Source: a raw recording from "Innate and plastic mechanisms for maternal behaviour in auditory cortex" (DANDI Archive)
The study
Mouse pups away from the nest emit ultrasonic distress calls, and virgin females can learn to retrieve them while co-housed with a mother and litter. The authors imaged calcium in excitatory or inhibitory neurons of the auditory cortex of female mice while playing tones, pup calls, or calls morphed to be faster or slower, to ask how much call sensitivity is innate and how experience and oxytocin shape it.

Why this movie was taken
It samples excitatory neurons of mouse NV77 (C57BL/6), a virgin female co-housed while slowed pup calls were played, 24 h after she first retrieved pups. Here pure tones were played; their times are not stored. In vivo two-photon imaging, one grey panel; a cell brightens as its calcium indicator (type not recorded) reports rising calcium with firing. The clip covers 0 to 59.14 s, about 0.26 s per frame, from raw frames 781-1014 of 1450. A 3-frame running mean (0.8 s) and slight smoothing blur fast events. Contrast is fixed; motion and bleaching are uncorrected. Scale is not recorded; the picture may be rotated or mirrored.

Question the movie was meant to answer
Which excitatory neurons, if any, change in calcium while tones are played, and when?

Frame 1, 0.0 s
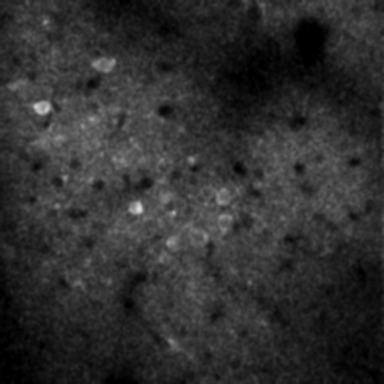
The excitatory neurons of this virgin female's auditory cortex lie in a mesh of their own dendrites and axons, the neuropil, whose combined indicator signal makes the diffuse glow. A tone reaches them through the cochlea, brainstem and thalamus; when a cell fires, calcium enters through voltage-gated channels and its indicator brightens within a fraction of a second, then fades over about a second or more. In auditory cortex generally, each neuron favours certain frequencies, neighbours often differ, and many tones evoke no spike, so sparse, variable responses are expected. The recording probes this tuning a day after she first retrieved pups.

At this moment most cells look quiet. A central cluster of somata shows faint rings around darker centres, as expected if the indicator fills the cytoplasm but is largely kept out of the nucleus. Three cells stand out: two toward one edge of the field and one beside the cluster. They may be firing, but heavy expression or indicator leaking into the nucleus would look the same; only change over time can tell. Small dark spots are probably unlabelled cells or cross-cut capillaries, and the broad dark zone is probably the shadow of an overlying vessel. A thin bright process away from the cluster is probably a dendrite or axon.

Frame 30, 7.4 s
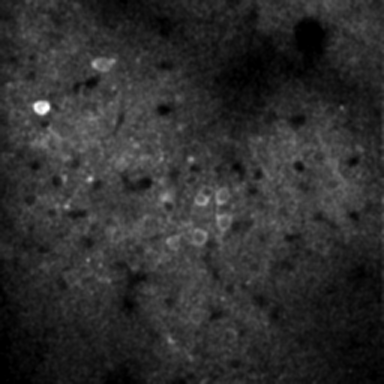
One excitatory neuron near the edge of the field fires strongly during this interval, probably a burst of spikes. Its soma jumps in brightness between 2.6 and 3.6 s, then declines but is still above its starting level at 7.4 s. At the peak a process leaving the soma also lights up, as do thin neurites nearby, whose parent cells can't be traced. All have dimmed by 4.9 s, perhaps because thin processes, with more membrane per volume, clear calcium faster than a soma.

The bright cell beside the cluster has faded into the neuropil by 1.3 s, so it was probably ending a calcium transient. The other edge cell holds nearly steady, favouring heavy expression over firing.

By 7.4 s one cluster soma has become a clear ring, possibly a fresh response, although a small focus shift could contribute, since a neighbouring ring has also sharpened. Activity is sparse and staggered, and without tone times I can't call any of it evoked.

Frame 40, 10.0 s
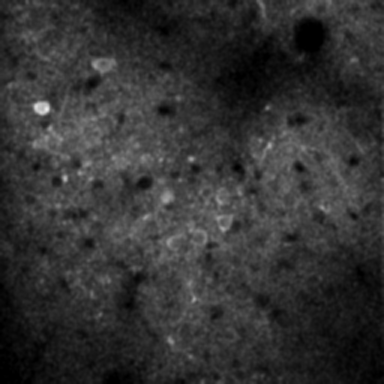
Calcium signals now appear mainly in small pieces of neuropil, one after another. One spot brightens around 7.9 s and fades by 8.7 s. A nearby one peaks at about 8.7 s and has largely faded by 10.0 s, and a short stretch of process beside the central cluster lights up at 9.2 to 9.5 s. Each is probably a neurite of a firing cell whose soma lies outside this plane, though local synaptic calcium entry is possible; the staggered timing suggests different sources. One soma joins them: a diffuse cell beside the cluster, probably lying partly out of focus, brightens from 7.9 s to a peak at 8.7 s and then fades, so it probably fired too.

The brightest cluster soma at 7.4 s dims sharply by 7.9 s and stays dim when the surrounding landmarks match again at 9.2 s, which favours a brief calcium response over focus alone. The edge neuron keeps declining slowly, consistent with calcium clearance after its earlier burst.

By 10.0 s the vessel and dark gaps have changed outline and more neurites are visible, so tissue has probably moved in depth; those can't be counted as newly active.

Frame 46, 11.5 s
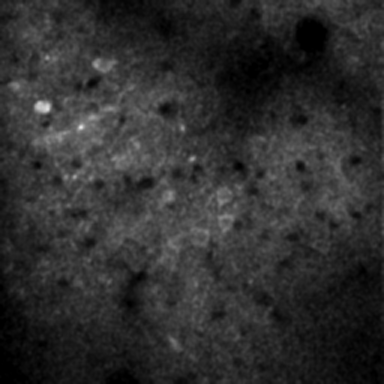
A long neurite below the two bright edge cells becomes active late in this interval. It is faint at 11.0 s, clearer at 11.3 s and brightest at 11.5 s, spanning about five soma widths. It brightens along most of its length together, as expected if spikes from its parent cell opened calcium channels throughout the process; single synaptic inputs would usually give a local signal. The same stretch also lit for about a second near 0.8 s, before the rounder edge soma fired, and stayed dark during that soma's burst at 3.3 s, so that soma is probably not its parent. The bright bead midway could be an axonal varicosity, a dendritic swelling or simply the best-focused piece. No connected soma is visible, so its parent cell is unknown.

Before that, two small neuropil spots rise around 10.8 to 11.0 s and weaken by 11.5 s, continuing the staggered pattern. Neither edge soma shows a new rise.

The cluster rings blur and several neurites across the field fade by 11.5 s, so the tissue has probably shifted in depth again. That could have brought the long neurite into better focus, but its earlier flash makes repeated activation more likely.

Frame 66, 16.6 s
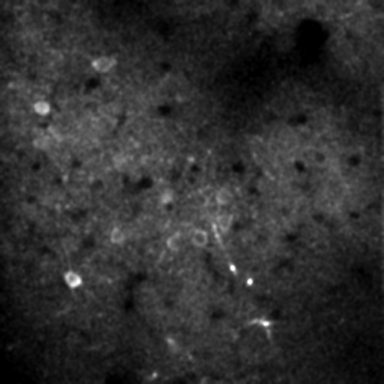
A previously inconspicuous excitatory neuron, off to one side of the central cluster, fires in two episodes. Its soma is barely a ring at 13.3 s, bright by 14.1 s, nearly faded by 15.9 s and bright again at 16.6 s. The fade means calcium was largely cleared before a second burst, probably of several spikes, drove it back up. Its nucleus stays darker, and a thin process from the soma, probably a dendrite, lights up with it. Dark gaps nearby hold their positions, so focus alone is unlikely.

Each rise has company. At 14.1 s one soma beside the edge cells and another above the cluster brighten briefly; at 16.6 s another ring appears, along with a row of bright neurite pieces beside and below the cluster, one of them branched. These pieces align, so they may be one active dendrite weaving through the plane. Shared input, perhaps a tone, could explain such grouping, but so could spontaneous network activity.

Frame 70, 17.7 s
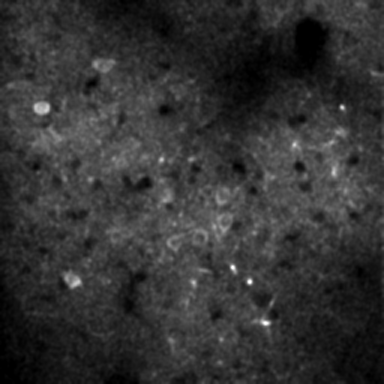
The excitatory neuron that fired twice is now clearing calcium from its second burst. Its soma is still bright at 16.9 s, then dims step by step to 17.7 s as pumps and exchangers probably remove calcium. The companion ring between it and the cluster also fades.

Activity appears elsewhere: several bright spots and short neurite pieces emerge in the neuropil on the far side of the cluster, faintly at 17.4 s and clearly by 17.7 s. The same set lit together, more weakly, at about 6.7 s. That shared recurrence favours branches of one firing cell, though neurites of several cells sharing input remain possible; no soma among them brightens clearly.

Focus has probably shifted too. Cluster rings sharpen, a dark gap opens beside the branched neurite, and one of its arms shortens as another appears. The thin stretch beside the cluster vanishes while the pieces below dip only briefly around 17.4 s, so its loss need not mean calcium fell. The beads and the branched piece dip and recover in step, which supports one parent dendrite for those; the thin stretch is less certain.

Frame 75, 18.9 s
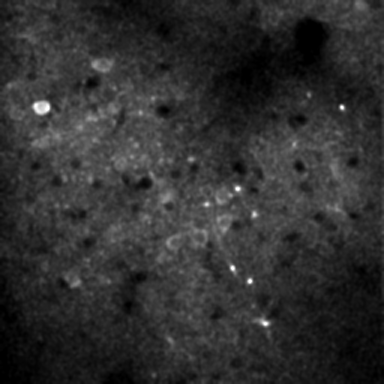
The rounder of the two bright edge neurons fires again, probably a second burst smaller than its first at 2.6 to 3.6 s: its soma climbs from 17.7 s to 18.4 s, then loses nearly half of that rise by 18.9 s. The rise is too large to come from the focus changes elsewhere, so calcium entry is the likelier cause. A long neurite below it brightens along its length from 18.2 to 18.7 s, then weakens. It is the stretch seen at 0.8 and 11.5 s, when this soma did not rise, so it probably belongs to another cell.

The neuron that fired twice dims to a faint soma, completing most of its calcium clearance. The neurite pieces beyond the cluster peak together around 17.9 to 18.2 s and mostly fade by 18.9 s, strengthening the case for a shared transient. The aligned beads and branched piece below the cluster climb to a second peak at about 18.2 s in step with one another, so their common parent probably fired again.

Activity then appears around the cluster: one spot emerges by 18.4 s, a second by 18.7 s and a third by 18.9 s, probably neurites crossing the plane. A thin process now runs from the cluster toward the bright beads, making their continuity more plausible. The branched neurite loses an arm as its neighbouring dark gap shrinks, so a depth shift may contribute.

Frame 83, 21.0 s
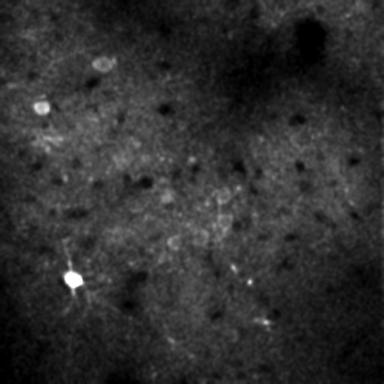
The excitatory neuron that fired twice at 14 and 17 s, well to one side of and below the central cluster, now fires its strongest burst so far. Its soma stays dim through 20.2 s, is very bright by 20.7 s and brighter still at 21.0 s. Several dendrites light up with it, probably basal ones spreading within the plane and one longer process, as back-propagating spikes open calcium channels along them. Its nucleus is darker at 20.7 s; by 21.0 s the display is saturated, hiding that difference. Nearby dark gaps largely hold, so focus cannot explain this rise.

The small soma beside the cluster that was fading at the start of the movie fires again: it peaks at about 20.5 s and is mostly cleared by 21.0 s, a brief response. Neurites below the edge cells also rise by 20.7 s. The rounder edge neuron slowly clears calcium, and the cluster's bright spots fade after about 19.7 s.

The aligned beads and branched neurite below the cluster fade together by 20.0 s and begin to return together by 20.7 s, their third joint rise. A common parent that fires repeatedly is the likelier explanation, although cluster rings change shape meanwhile, so depth movement may alter their brightness.

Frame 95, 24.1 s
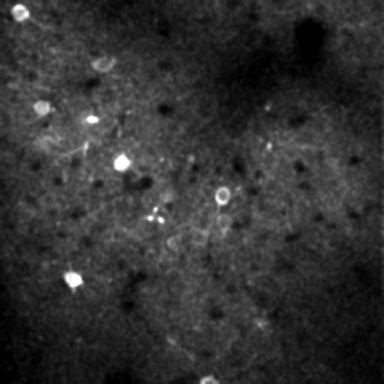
Several excitatory neurons become active almost together, the broadest somatic coactivation so far. A soma between the edge cells and the cluster starts brightening by 23.6 s and is intense at 24.1 s, when the top cluster soma is a bright ring and a cell at the field's corner has appeared. Another, cut by the field border, is already visible at 23.6 s. Dark gaps hold their places, so focus cannot explain this. Probably shared input drove them, whether a tone or a spontaneous network event. The top cluster soma starts about half a second after the others, so it was probably recruited later or needed more input to fire.

Neurites join in: three neighbouring spots, perhaps branches of one cell, brighten beside the cluster, as do pieces near the edge cells and beyond the cluster.

Earlier, the strongest burster's dendrites fade by 22.5 s while its soma stays very bright, consistent with faster clearance in thin processes, though saturation may hide somatic decline. Two spots flanking the top cluster ring, which lit together around 19.5 s, peak again at 21.5 to 22.0 s while that soma stays dim. They rise and fall in step, so they probably belong to one other cell.

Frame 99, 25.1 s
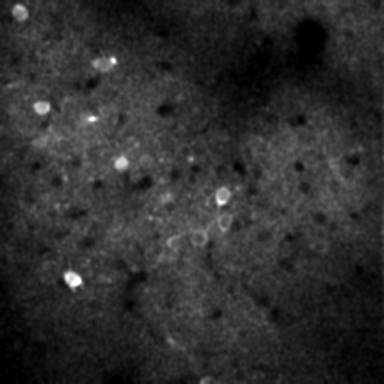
The coactivation is ending, and the neurons that joined it are clearing calcium, with no sign that it spreads. The soma between the edge cells and the cluster is still intense at 24.6 s but only moderately bright by 25.1 s, while the corner and border cells also dim. The three spots beside the cluster fade in step from 24.6 s and are nearly gone by 25.1 s, which fits branches of one cell, though shared input or focus could also link them. The top cluster soma, which rose last, peaks at 24.6 s and has lost about half of its rise by 25.1 s. Its later brightness therefore reflects a later onset, and it shows no sign of slower clearance.

One late signal appears: a compact spot at the border of the less round edge soma rises at 24.3 s, peaks at 24.8 s and is starting to fade by 25.1 s. It had flared at about 6.7 and 22.3 s as well. The soma itself brightens only slightly, which spill from the spot could explain, so the spot is probably another cell's neurite in contact or overlapping.

The other cluster rings sharpen and neurites on the far side change, suggesting another depth shift, so part of the neurite loss may be focus.

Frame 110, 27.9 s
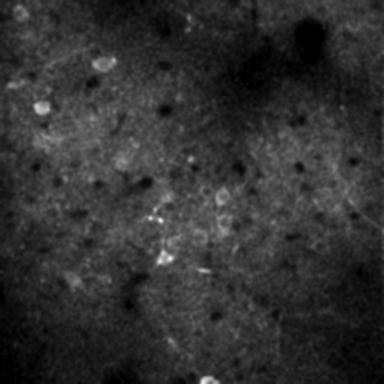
A new excitatory neuron just below the cluster fires, probably a burst, as the earlier coactivation finishes clearing. Its soma is indistinct at 27.4 s but bright and triangular at 27.9 s, as in a pyramidal cell. A thin process rises from its apex, probably its apical dendrite, as back-propagating spikes open calcium channels along it. The bright beads beyond it, beside the cluster, are the three spots that lit at 24.1 s while this soma stayed dark. They return slightly before it, by 27.6 s, so they probably belong to another cell that may share its input. Cluster rings change shape, so depth may contribute, but nearby dark gaps largely hold.

The border-cut soma also brightens again, slightly at 26.9 s and strongly by 27.9 s, suggesting further responses. Earlier, a short neurite below the cluster and a long branched one farther away appear by 26.9 s and are clear at 27.4 s; the branched one then fades, so they precede the triangular cell's somatic rise. The same pair lit together near 2.3 s, so they may share a parent.

The soma between the edge cells and the cluster mostly clears by 26.6 s. The strongest burster stays brighter for longer and is dim only by 27.9 s, probably because its calcium load was larger or its firing lasted longer. The spot on the less round edge cell also fades while that soma barely changes, supporting a separate source.

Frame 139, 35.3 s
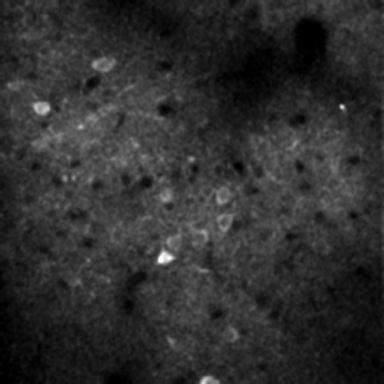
The triangular, probably pyramidal, neuron just below the cluster dominates this interval, firing strongly twice. Its first rise saturates the soma at 28.4 to 29.2 s, then calcium clears through 30.5 s to a modest level at 31.7 s. A second burst refills it by 32.8 s; it is still saturated at 34.1 s, probably from prolonged or repeated firing, and clearing by 35.3 s. Neighbouring rings stay visible during the dip, so focus alone is unlikely. Its upright process, probably the apical dendrite, is bright near each peak and lost earlier than the soma. The beads beside the cluster are already gone at 29.2 s and do not return with the second burst, as expected for another cell's neurite.

Elsewhere activity is smaller. Neurites flanking the rounder edge cell and a small ring near the strongest burster appear at 29.2 s and fade by 30.5 s. The strongest burster itself rises weakly at about 31.2 s, near the time that the short neurite below the cluster lights again. The border-cut soma stays raised, with further peaks at about 33.3 and 35.1 s. Beyond the cluster, one compact spot peaks at 34.0 s, and the far-side set seen at 17.9 s lights together again at about 34.6 s, which supports one parent cell for that set. By 35.3 s, long neurites near the edge cells appear, though depth movement may contribute.

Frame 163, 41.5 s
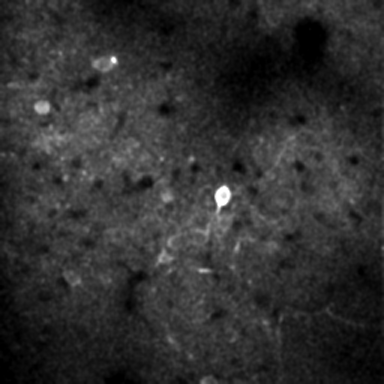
The top cluster neuron fires the strongest visible response of this interval, probably a burst. Its soma is an ordinary ring at 40.5 s and saturated by 41.5 s, with a dimmer nucleus still visible. A short process from its lower end lights up, probably a dendrite filled with calcium by back-propagating spikes, though an axon is possible. The short neurite below the cluster and the long branched one farther away brighten together too, as they did near 2.3 and 27.2 s, but their parent is unknown. Neighbouring rings blur, so depth adds some neurites, but not a somatic rise this large.

Before that, a soma well to one side of and below the cluster, the earlier strongest burster, responds at 36.4 s and more strongly at 38.4 s, clearing partly between. The triangular neuron clears by 37.4 s, then shows two weaker rises, at 38.4 and 40.2 s. On the other side of the cluster, a star-shaped neuron lights up with a branching process from 38.4 s, peaks at 39.2 s and mostly clears by 40.5 s. Neurites near the edge cells also join at 38.4 s. This grouping suggests shared input.

The compact spot on the less round edge cell returns at 41.5 s with little change in its soma, again favouring a separate source.

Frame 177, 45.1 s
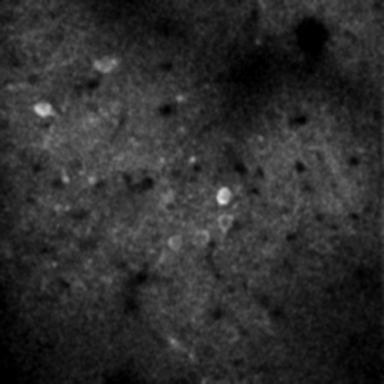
The top cluster neuron passes its calcium peak and spends most of this interval clearing the load. Its soma is fully saturated at 42.0 s, hiding the dimmer nucleus, stays near that ceiling through 43.0 s and declines visibly from 43.3 to 45.1 s, though it is still the brightest cell. Its process fades much sooner, losing half of its rise within about half a second of its 42.0 s peak, while the soma takes until about 44.7 s, again as expected if thin processes clear faster. Saturation makes the soma's lag look somewhat longer than it is.

Other sources peak around the same time: the spot on the less round edge cell, a new compact spot between the edge cells and cluster, and the short neurite below it are all bright at 42.0 s. The neurite is gone by 42.8 s, the new spot largely by 43.3 s, and the edge-cell spot by 45.1 s. Shared input is possible, but depth movement probably contributes to the neurite loss.

A separate spot above the cluster, toward the vessel shadow, rises by 43.8 s, peaks at 44.3 s and fades by 45.1 s, probably a later-active neurite.

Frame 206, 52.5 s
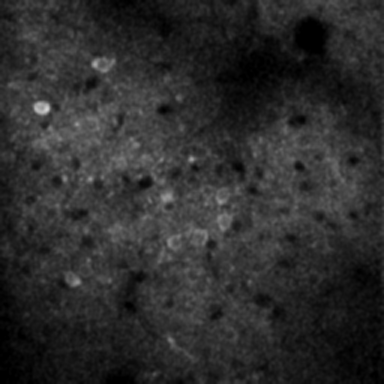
The excitatory neuron well to one side of and below the cluster, the earlier strongest burster, fires again in a prolonged response. Its soma is lost in the neuropil at 45.1 s, a clear ring by 46.3 s and intense by 46.9 s, and stays high through 48.4 s, so it probably kept firing. It falls by 49.4 s, rises again to a smaller peak at 50.2 s, and fades to a modest level at 52.5 s. That second peak points to renewed firing, although a small tissue shift near 49 s may have deepened the dip. The nucleus stays darker early in the response, which suggests that the indicator is still largely excluded from it.

The top cluster neuron is still clearing when it brightens again, modestly, at 46.6 to 47.1 s, together with this burst. It returns to a faint ring only by about 49.5 s. Its roughly eight-second decay was therefore probably prolonged by renewed firing, though part of the bump could be focus.

Other activity is brief. The small soma beside the cluster that was active at the start and at 20.5 s peaks at about 46.1 s, a short neurite below it lights at 47.6 s, and two compact spots nearby at 48.6 s. The star-shaped neuron on the other side of the cluster shows a weak second response at about 49.2 s. Their staggered timing suggests separate sources.

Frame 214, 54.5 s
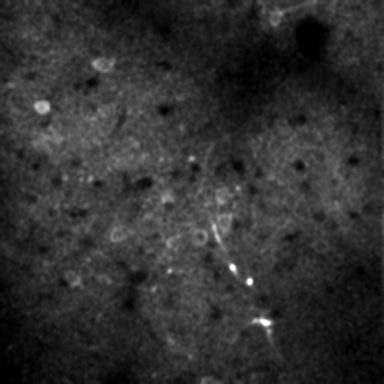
An unseen excitatory neuron probably fires a strong burst, filling a long neurite with calcium as spikes spread along it. From only faint traces at 53.8 s, a smooth stretch beside the cluster, two beads and a branched piece below become intense together by 54.3 s and stay so at 54.5 s. They lie on one curved path resembling the aligned pieces seen near 16.6 and 20.7 s, so their repeated joint activation strengthens the case for one dendrite weaving through the plane. The beads may be where it crosses the plane. No soma connects visibly; the adjacent cluster ring barely brightens, so it is an unlikely parent.

A soma near the large vessel and its process also brighten by 54.3 s, as do a ring to one side of the cluster and small neurite spots, suggesting shared input. A border-cut soma is already visible at 53.8 s. Cluster rings sharpen beforehand and dark gaps shrink, so depth contributes, especially to the fainter signals.

The earlier strongest burster keeps clearing calcium.

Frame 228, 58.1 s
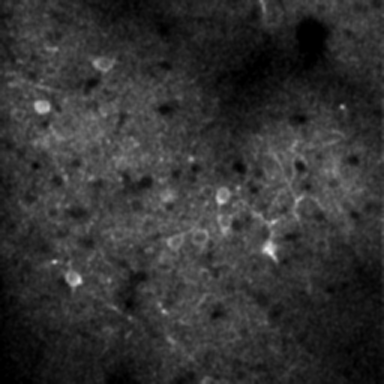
Several excitatory neurons become active together at the end of this interval, after a quieter stretch. By 58.1 s a cell beside the cluster, barely a haze at 57.6 s, has an intense, irregular soma, with a process rising to a branch point and arms spreading from it. It is the star-shaped cell that responded at 39.2 s and weakly at 49.2 s, and this is its strongest response. Spikes probably back-propagated into these dendrites, though the "soma" could be a thick dendritic branch point. Part of the farther mesh is the set of far-side pieces that lit at 17.9 and 34.6 s without this soma, so another cell's neurites are probably active too. The earlier strongest burster refires at the same moment, and neurites light up near it and beside the edge cells. Cluster rings and dark gaps largely hold, so depth alone is unlikely; shared input, possibly a tone, is plausible.

Earlier, the long neurite clears: its smooth stretch fades by 55.0 s, then both beads and the branched piece drop together by 55.8 s, further supporting one parent. The top cluster neuron fires in two episodes: it peaks at 55.6 s, loses more than half of that rise by 56.6 s, reaches a higher second peak at 57.3 s and is declining by 58.1 s. Its soma looks more filled at the second peak, so a small focus change may have added to it.

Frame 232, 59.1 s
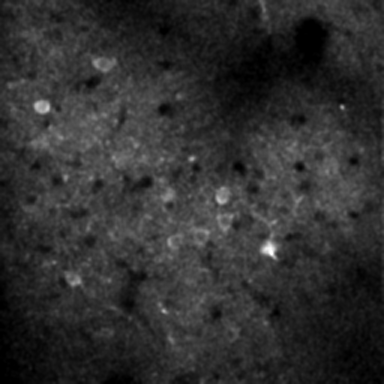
The neuron beside the cluster now clears its dendrites while its soma stays loaded with calcium. Its rising process and branch point are brightest around 58.4 to 58.6 s, then dim by 59.1 s. The soma remains intense, probably because it has less membrane per volume and clears more slowly, though possible saturation could hide some decline. This lasting signal favours a true soma over the thick dendritic branch point I considered earlier.

The farther forked neurite peaks at about the same time and fades nearly in step, and one arm from the branch point aims toward it. A single dendritic tree is plausible, but the gap never closes, so another cell sharing input remains possible.

The probable earlier strongest burster dims clearly by 58.9 s, as do neurites near it, so its response was shorter. The top cluster neuron declines only slightly. Dark gaps largely hold, but the cluster rings change shape, so depth may add to the neurite loss. Without tone times, this coactivation cannot be called evoked.

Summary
Excitatory cortical neurons admit calcium through voltage-gated channels when they spike, then clear it over seconds. Here activity was mostly sparse and staggered, with many of the same cells firing repeatedly, over a neuropil whose depth sometimes shifted. The rounder edge neuron fired at 2.6-3.6 s and again, less, at 17.9-18.4 s. One neuron well to one side of the cluster recurred most, peaking near 14.3, 16.9, 21.2, 36.4, 38.5, 47-48, 50.2 and 58.4 s, with a weak rise at 31.2 s. A small soma beside the cluster was active at 0, 20.5 and 46.1 s. Several cells coactivated around 23.6-24.6 s, the top cluster neuron joining about half a second late. The triangular, probably pyramidal, neuron fired at 27.9-29.2 s and again from 32.3 s, with weaker rises at 38.4 and 40.2 s. The top cluster neuron saturated from 41.5 s, rose slightly again at 47.1 s before clearing, and fired twice more at 55.6 and 57.3 s. A star-shaped neuron on the other side of the cluster responded at 39.2 s, weakly at 49.2 s, and most strongly at 58.4 s, lighting its dendrites. Many other visible cells showed no clear transient.

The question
Partly answered. The movie shows which neurons had large calcium rises and when: the cells and times listed above, plus the soma between the edge cells and cluster and a corner cell (about 24.1-24.3 s), and a border-cut cell (24.1 s, 28.2-29.2 s and several smaller peaks). Weak responses and neurite signals are less certain, because depth movement and saturation confuse them. It cannot show whether tones caused any rise, since tone times are missing; the rises showed no reliable regular rhythm that could stand in for them. A baseline recording of this mouse shows the same field, judging by its vessels and dark gaps, and there the less round edge cell fires strongly while here it is nearly steady. That recording used pup calls, so the difference cannot be assigned to experience, and oxytocin was not tested.

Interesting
1. Separate neurite pieces repeatedly lit in fixed sets. Two beads and a branched piece rose together near 16.9, 18.2, 21.2 and 54.5 s, and a far-side set near 6.7, 18, 34.6 and 58.4 s, neither with a visible parent soma. Each could be one dendrite or tree weaving through the plane; the in-step timing makes me fairly confident, though cells sharing input are possible. Volumetric imaging or tracing a sparsely labelled cell would test this.

2. Thin processes dimmed before their somata in several cells. In the top cluster neuron the process lost half its rise within about half a second of its peak and the soma in nearly three. Diameter can alter calcium decay as well as peak size (PMC4107854), so a higher membrane-to-volume ratio is a plausible cause. The timing is convincing, the mechanism a guess; saturation exaggerates the somatic lag and depth shifts could add to it. Motion-corrected, unsaturated dual-plane imaging with controlled spike trains would test it.

3. The recurrent burster fired at irregular intervals with responses of varying size. It could be broadly tuned, variably responsive to one tone, or spontaneously active. I am confident of the recurrence, but not the cause. Repeated tones at known times, interleaved with silence, plus cell-attached recording would separate these.

